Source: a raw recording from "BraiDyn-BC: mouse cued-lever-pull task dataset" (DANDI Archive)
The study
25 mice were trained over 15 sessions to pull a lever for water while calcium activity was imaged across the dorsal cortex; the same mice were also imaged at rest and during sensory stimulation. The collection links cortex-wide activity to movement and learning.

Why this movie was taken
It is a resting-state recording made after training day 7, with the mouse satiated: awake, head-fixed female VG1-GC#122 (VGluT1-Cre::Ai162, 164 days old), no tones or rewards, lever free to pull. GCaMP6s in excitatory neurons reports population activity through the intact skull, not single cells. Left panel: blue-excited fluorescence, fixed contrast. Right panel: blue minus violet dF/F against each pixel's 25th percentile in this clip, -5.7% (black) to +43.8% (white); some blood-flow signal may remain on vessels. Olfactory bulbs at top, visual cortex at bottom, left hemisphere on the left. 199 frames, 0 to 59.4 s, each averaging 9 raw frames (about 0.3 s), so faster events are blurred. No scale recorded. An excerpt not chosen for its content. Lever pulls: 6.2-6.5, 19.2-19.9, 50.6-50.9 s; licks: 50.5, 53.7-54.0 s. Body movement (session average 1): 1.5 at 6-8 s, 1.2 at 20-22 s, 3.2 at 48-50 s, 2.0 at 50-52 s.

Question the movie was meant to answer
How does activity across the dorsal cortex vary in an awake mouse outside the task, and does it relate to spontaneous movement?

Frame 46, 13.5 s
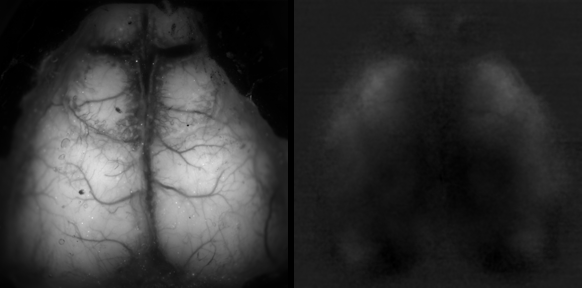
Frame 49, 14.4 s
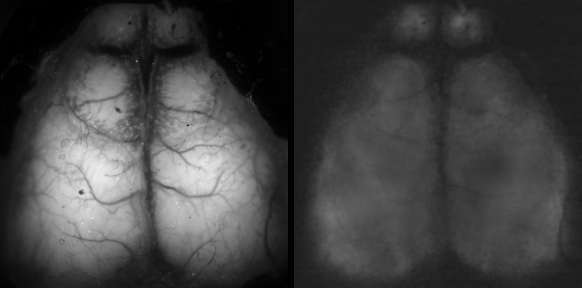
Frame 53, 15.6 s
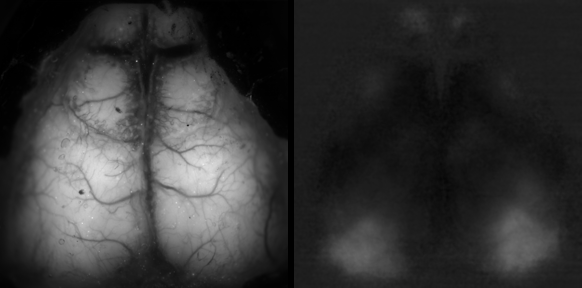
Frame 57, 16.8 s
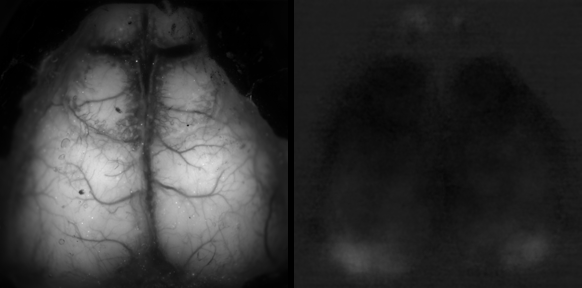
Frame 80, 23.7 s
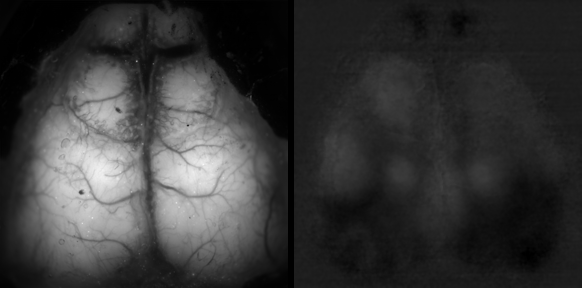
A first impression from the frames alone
Anterolateral motor cortex is active alone about 0.9-1.2 s after several volleys. Seen: a symmetric pair of anterolateral crescents stands out while most of the cortex is low at 13.5, 31.5, 42.3 and 59.4 s, 0.9-1.2 s after the volleys at 12.6, 30.3, 41.4 and 58.5 s. Fainter pairs appear at 15.6 and 25.2 s. At 59.4 s the signal rises again after dipping, so that case is not slow GCaMP6s decay. Known: this region takes part in licking and motor preparation, but no lick is logged then. Inference: it may be an afterdischarge, a rebound through motor thalamus, or unlogged jaw or tongue movement triggered by the volley.

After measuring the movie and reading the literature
Front-side motor cortex sometimes lights up alone
In a resting mouse, a matching pair of front-side motor areas became active again about one second after 2 of 16 cortex-wide bursts, but other movies showed this after only 1 of 39 bursts, so a regular echo is not supported and the cause is untested.

First, what is missing: no face video or electrophysiology could be examined, so the cause of these events is untested. The main test of a regular echo, repetition in other movies, came out against it.

The claim was that anterolateral motor cortex (ALM) is active alone about 1 s after several cortex-wide volleys at rest, as an afterdischarge, rebound or hidden orofacial movement. A true second rise is seen after 2 of 16 volleys. After 30.3 s, ALM falls to 5% and climbs to 13% by 31.5 s while hindlimb and medial motor cortex fall below baseline; after 58.5 s it dips to 14.8% and ticks up to 17.0% in the final frame. Blue fluorescence alone shows both and the inferred violet signal does not, and region placement does not matter. They are calcium signals, not slow decay or blood flow.

At 13.5 and 42.3 s ALM only decays. It decays more slowly than the rest of cortex there, and the 13.5 s decay-removed map still resembles the 31.5 s one (r = 0.66), so weak extra input at 13.5 s remains possible. At 15.6 and 25.2 s ALM is at 0-1%.

Is the timing real? The 16-volley average has no distinct ALM peak at 1 s. Shift tests are nominally positive (p = 0.026; p = 0.005), but lose significance without the two events (p = 0.12 and 0.13), and those events suggested the lag. By rate, two of 16 is unremarkable (binomial p = 0.31). Other movies show 1 of 39, including 0 of 13 in the same mouse on day 1. Against my reading, both strict ALM-alone onsets in this movie lie 0.9 s after a volley. For it, 11 of 14 such onsets over six movies do not, three of them in a movie without detected volleys, and the 5.4 s crescent, 3.9 s after a volley, matches the 31.5 s map at r = 0.79 though visual cortex is active too.

I therefore favour occasional ALM activation that sometimes follows a volley by chance. Five of eight onsets with a later volley precede it by at most 1.2 s; this was not tested against chance. A movement role is plausible because ALM units fire around spontaneous licks and pulls (PMC10255067), but only 3 of 14 onsets lie near a logged action.

The passages read of the dataset paper do not report this and say aberrant brief events were not seen. The nearest work opened describes spontaneous regional motifs (PMC5328594). Limits: 0.3 s averaging, one-minute excerpts, hand-placed regions, one decay factor for most tests.

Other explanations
1. Afterdischarge or thalamic rebound triggered by some volleys: about 15%. For: 2 of 2 strict onsets here at 0.9 s and nominal shift tests. Against: 14 of 16 volleys lack it, including those strongest in ALM (12.6, 43.8 s), and 38 of 39 elsewhere lack it. No electrophysiology.
2. Unlogged jaw, tongue or whisker movement triggered by the volley: about 10%. Location fits; no lick logged and load sensor 0.6 at 30-32 s and 0.5 at 58-60 s. Against a general tie to logged acts: only 3 of 14 ALM-alone onsets lie within 1 s of the pull or lick times used (not scored for the second task movie, which had none of these onsets). Small orofacial movement is not measured.
3. ALM leads the next volley: about 8%. 5 of the 8 strict onsets with a later volley precede it by 0.3-1.2 s; not tested against chance. Against: only 3 of 16 volleys here, and 6 of 40 in other movies, have an ALM-selective rise in the preceding 0.6 s.
4. Blood flow: under 3% for the two rises. At 13.5 s the correction adds about 3% more to ALM than to S1, so it helps that crescent stand out.
5. Interictal-like transgenic events: under 5% for the second rise. Steinmetz et al. describe brief bilateral antero-lateral events, double-peaked LFP in one mouse; 0.3 s bins cannot test width, and the dataset paper reports none.

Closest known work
Nearest: PMC5328594 (Xiao et al. 2017), opened by passages: spontaneous cortex-wide motifs in awake and anaesthetised mice, with cortical spike-triggered maps largely predicted by regional connectivity. Same: regional spontaneous patterns. Differs: spike-triggered maps; no ALM second peak in the passages. What is left as new is only two ALM re-rises about 1 s after a volley, not shown to be linked to it.
PMC12871110 (Shank3 preprint), opened by passages: widefield motifs around spontaneous movement, some symmetric, some motor. No post-volley ALM event in the passages.
PMC10255067, opened by passages: ALM units fire around spontaneous licking and forelimb pulls, and ALM stimulation moves mouth or tongue. Supports a movement reading in principle; electrophysiology only.
PMC5604087 (Steinmetz et al. 2017), opened by passages: brief bilateral events largest in antero-lateral cortex in some GCaMP6 lines. Similar region; no ~1 s echo in the passages.
PMC10645427 (Mesotrode), opened by passages: widefield imaging with self-initiated orofacial movement; no second ALM peak in the passages.

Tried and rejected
Blood flow: rejected for the two rises by blue alone and inferred violet. Saturation: ALM disc 0% in the left panel, right panel 0.02% at ceiling and 0.35% at floor. Region placement: four shifts keep the result. Regular echo: aligned averages, shift tests, leave-out tests, four decay factors, five other movies. Positive control: the rising-ALM, falling-rest criterion finds the visible crescents at 5.4, 31.2-31.5 and 59.4 s. The lag-0.9 s average map shows a faint ALM rim, mixing decay with the two real events. Display and excerpt: per-pixel 25th-percentile baseline and display scale cannot make a trace rise in time; 0.3 s averaging could merge faster events and hide onset order; the one-minute excerpt cuts off the 59.4 s event and limits the counts. Searches showed no paper on a ~1 s ALM echo, judged from titles and openings of open papers.

